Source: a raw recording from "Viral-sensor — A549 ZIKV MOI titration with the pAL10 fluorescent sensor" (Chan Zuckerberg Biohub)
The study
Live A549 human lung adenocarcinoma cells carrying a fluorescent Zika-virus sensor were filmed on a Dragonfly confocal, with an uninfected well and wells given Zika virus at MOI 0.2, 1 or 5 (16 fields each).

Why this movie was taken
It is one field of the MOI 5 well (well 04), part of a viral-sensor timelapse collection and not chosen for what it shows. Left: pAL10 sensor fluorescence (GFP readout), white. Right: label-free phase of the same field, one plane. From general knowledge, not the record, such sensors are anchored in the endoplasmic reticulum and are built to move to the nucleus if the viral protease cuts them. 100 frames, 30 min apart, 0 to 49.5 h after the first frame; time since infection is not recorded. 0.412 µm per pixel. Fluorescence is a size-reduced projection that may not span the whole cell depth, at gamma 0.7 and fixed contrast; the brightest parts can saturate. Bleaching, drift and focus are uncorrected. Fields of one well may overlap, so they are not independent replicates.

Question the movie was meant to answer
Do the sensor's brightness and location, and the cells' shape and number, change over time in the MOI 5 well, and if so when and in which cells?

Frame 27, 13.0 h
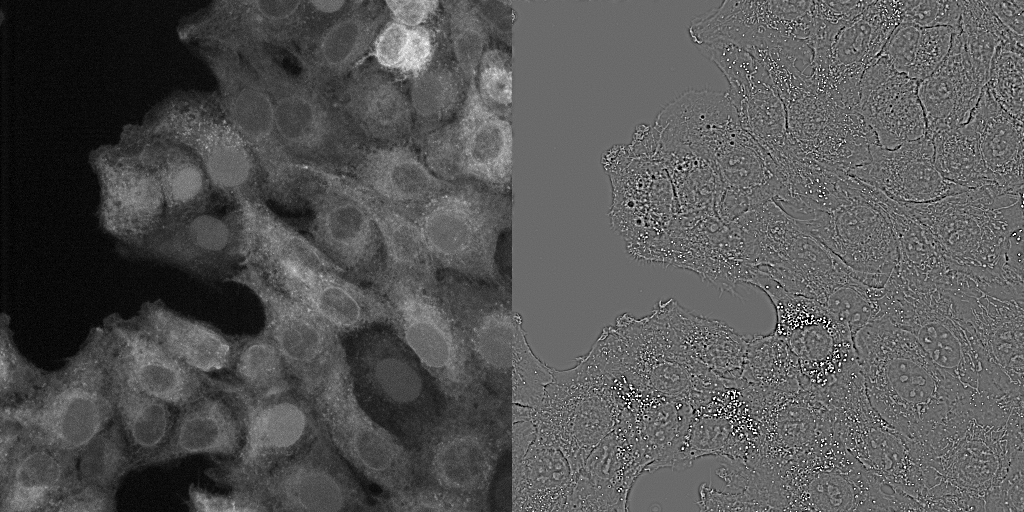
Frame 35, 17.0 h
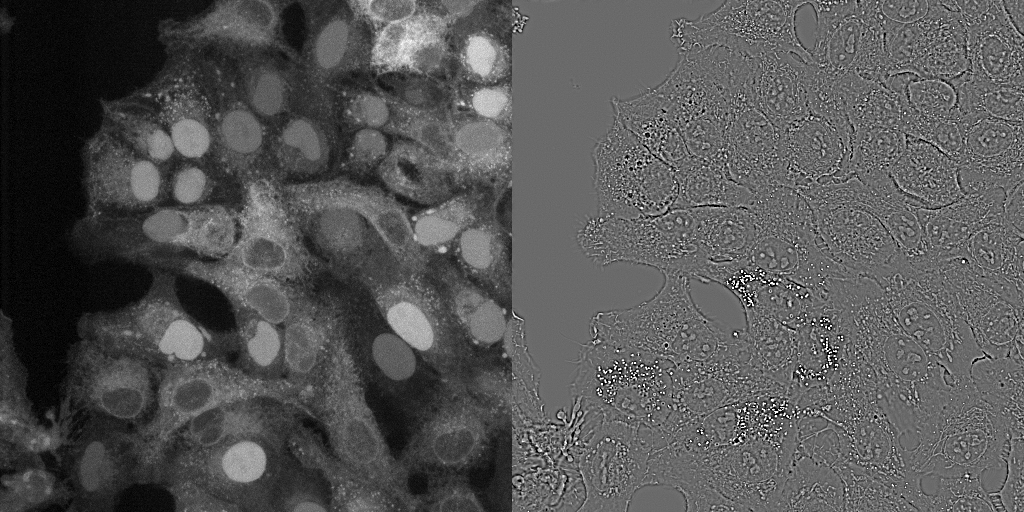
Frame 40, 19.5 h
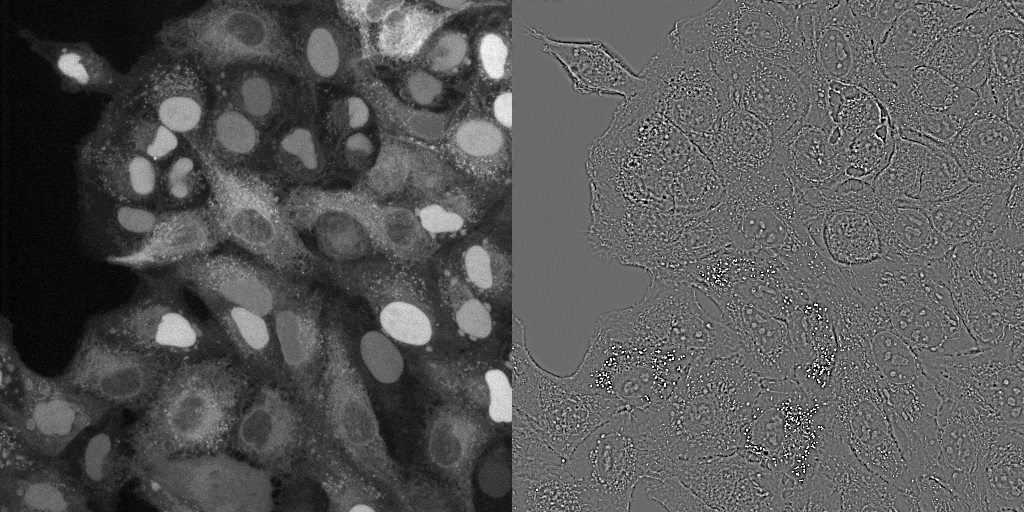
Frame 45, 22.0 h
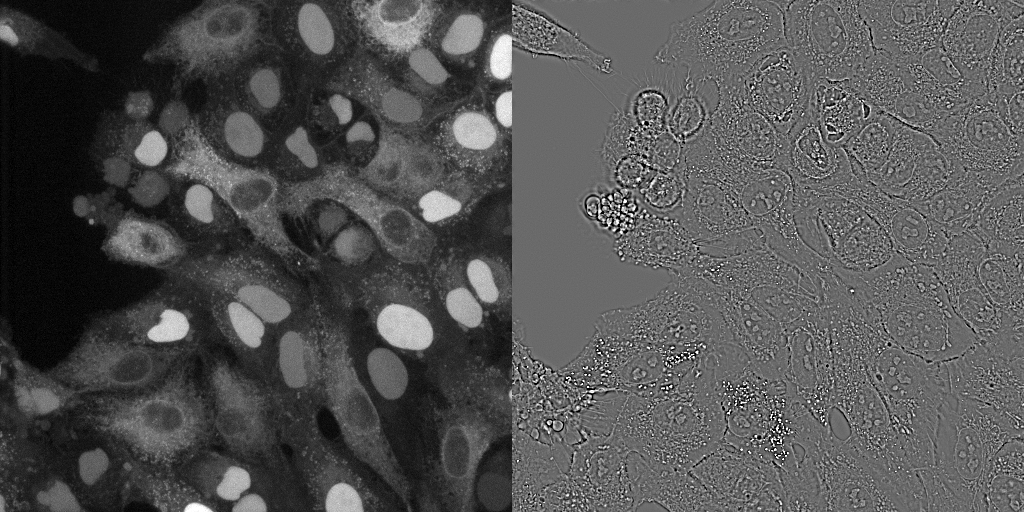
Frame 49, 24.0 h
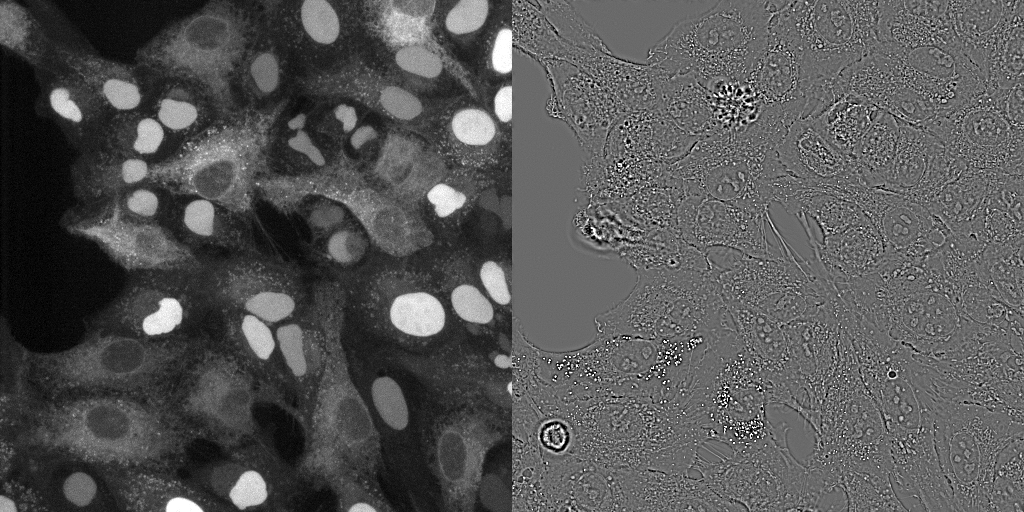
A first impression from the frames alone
Sensor cutting may come in two waves, suggesting secondary infection. In this movie conversions cluster at about 11-20 h, no clear new one is identified from about 25 to 38 h, and new ones follow at 39-40 h and 45-47.5 h, several near earlier corpses and long-converted cells. Flaviviruses release new virus about a day after infection, so late converters could be infected by progeny. A slow primary infection, rare protease activity or higher sensor load could also delay conversion. The bimodality is inferred from few tracked cells, with no count of cells at risk.

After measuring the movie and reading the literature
Late sensor switches: too few for two waves
After most Zika-treated cells switched their sensor at about 12–22 h, five more nuclei switched late in this movie, but they come from only three cell families, and 12 late switches pooled over four overlapping-well fields do not show a clear second wave.

The test that would settle this, blocking new entry after the first wave, was not part of the experiment. Scoring all 48 infected fields was not possible either. What follows is therefore about shape, not cause.

Most cells in this MOI 5 field keep the sensor outside a dark nucleus until about 12 h on the movie clock. Between about 12 and 22 h a large share fill their nuclei with signal. The first reader saw a pause, then new switches near 39 h, and suggested a second round of infection.

The pause is there in this field: 0 conversions among about 12–14 unconverted cells between frames 51 and 77. The late switches are also real: nuclei go from darker than the cytoplasm to 1.7–4.9 times brighter, while one tracked neighbour stays dark. No jump or duplicated frame explains this.

What changes is the count. Of five late nuclei, two are sisters from a division at frame 77 and two are sisters from a division at frame 73. With the large lower cell, that is three lineages. Both sisters switch in 2 of 2 divisions, which hints that the mother was already infected. Division alone is not enough, because the division at frame 51 rebuilt dark nuclei.

Three other fields of the same well lack the pause, with conversions at about frames 51, 54, 56, 61, 74 and 76. Over four fields, 12 late lineages split 5 and 7 between the two halves of the period. Their longest quiet spell, 6.5 h, is matched by a third of uniform draws. Main's empty stretch has p 0.15–0.29 against the other fields' rate.

Some measurements point the other way. Treating all nuclei as independent lowers the p values to 0.135 pooled and 0.02 in main. The MOI 0.2 field has five events at about 14.5–19 h and four at 32–40 h, with p between 0.05 and 0.31 depending on the span. Later converters lie nearer to corpses, untested, yet have fewer converted cells around them. With 12 events, a small second wave could be missed.

Secondary infection is a reasonable cause of part of the tail: a similar Zika sensor in A549 converts from 8–9.5 h, and dengue in A549 is released from 16 h, with later positives ascribed to spread. Slow primary infection fits about as well. The record is silent. The general idea is in print, so what is left as new is a few single-cell times, not a second wave.

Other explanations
1. Secondary infection by progeny (about 45% for at least some late events; about 15–20% that it makes a separable second peak).
Needed tests, not run: entry block or neutralising antibody, time since infection, all fields.
FOR: a Zika reporter in A549 converts from 9.5 h or 8 h after infection (PMC5850402) and dengue is released from A549 from 16 h (PMC4697809), so conversions after about 36.5 h are late enough. The MOI 0.2 field has 4 later events (frames about 65–81) after 5 earlier ones (about 30–39).
AGAINST: events at 25–30 h may be early for that cycle. In main at frame 76, 4 later converters against 10 others were not nearer to converted nuclei (22–43 against 13–31 µm, p 0.11) and had fewer within 70 µm (p 0.03; a check, post hoc, sisters included). Distances to the three corpses I marked were 16–63 µm against 26–122 µm, which leans the other way and fits the first reader's remark, but no test was run on them. Field 001002 had about 16–17 unconverted cells and 1 late converter, although most deaths there come too late (after frame 85) to be a strong test.

2. Slow primary infection or late protease build-up (about 40%).
FOR: the tail runs on from the first wave. In 2 of 2 dividing lineages in main both daughters switched, which suggests, without proof, that the mother was already infected.
AGAINST: it must explain delays of over 20 h after the peak.

3. Mitosis lets uncut sensor into nuclei (about 5%).
FOR: 2 divisions (D in main, one in 000001) gave grey-bright nuclei within 1–4 frames.
AGAINST: the division at frame 51 rebuilt dark nuclei, E's daughters waited about 7.5 h, and H and the frame-61 and frame-90 cells of 000001 switched with no division seen just before.

4. Drift, focus, projection or display (under 3%). AGAINST: checks.

5. Sensor leak without virus (about 5%).
FOR: the MOI 0.2 field has bright nuclei at frame 1, and only one sparse uninfected movie was checked.
AGAINST: those are bright from the start; 0 conversions seen uninfected.

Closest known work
Nearest opened: PMC4697809 (passages). Dengue reporter virus in A549, live imaging at MOI 0.2. Release from 16 h, reporter visible at about 20–22 h, and most cells turning positive at 36–72 h 'likely' reflect secondary infection; IFN limits spread. Same: late positives in A549 explained by spread. Differs: dengue, low MOI, viral reporter.

PMC5850402 (passages): Zika protease-cleaved nuclear GFP reporter in A549, live imaging at MOI 10. Same: conversion in infected cells, none in mock, fraction rising within 28 h and then a plateau. Differs: a field fraction; the passages I read describe no second wave.

Left as new: only per-cell late conversion times at MOI 5 with this sensor, including 2 lineages in main in which both sisters switch. Too few to claim a wave.

Not opened: PMC7290589 (abstract; interferon restricts Zika in A549) and PMC9640912 (abstract; protease-cleaved dengue reporter).

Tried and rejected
Automatic detection and linking of bright nuclei: a check returned nothing; the later tracker broke tracks and a check gave 0–9 false hits in the uninfected field, so it was kept only as a trend. Hand-interpolated N/C traces fail for small post-mitotic cells and for cell M2 in field 002002 (bright perinuclear cytoplasm under the disc); its onset of about frame 77 was read from images. In a check an onset was entered as frame 54 that closer views put at about 51; corrected in checks. The pair at about frame 51 was counted once as presumed sisters, not verified; counting it twice changes p to 0.27. The a check run labelled 'nuclei 15' holds 16 nuclei. Fisher comparison of main with the other fields: p 0.20. The spatial comparison was post hoc.

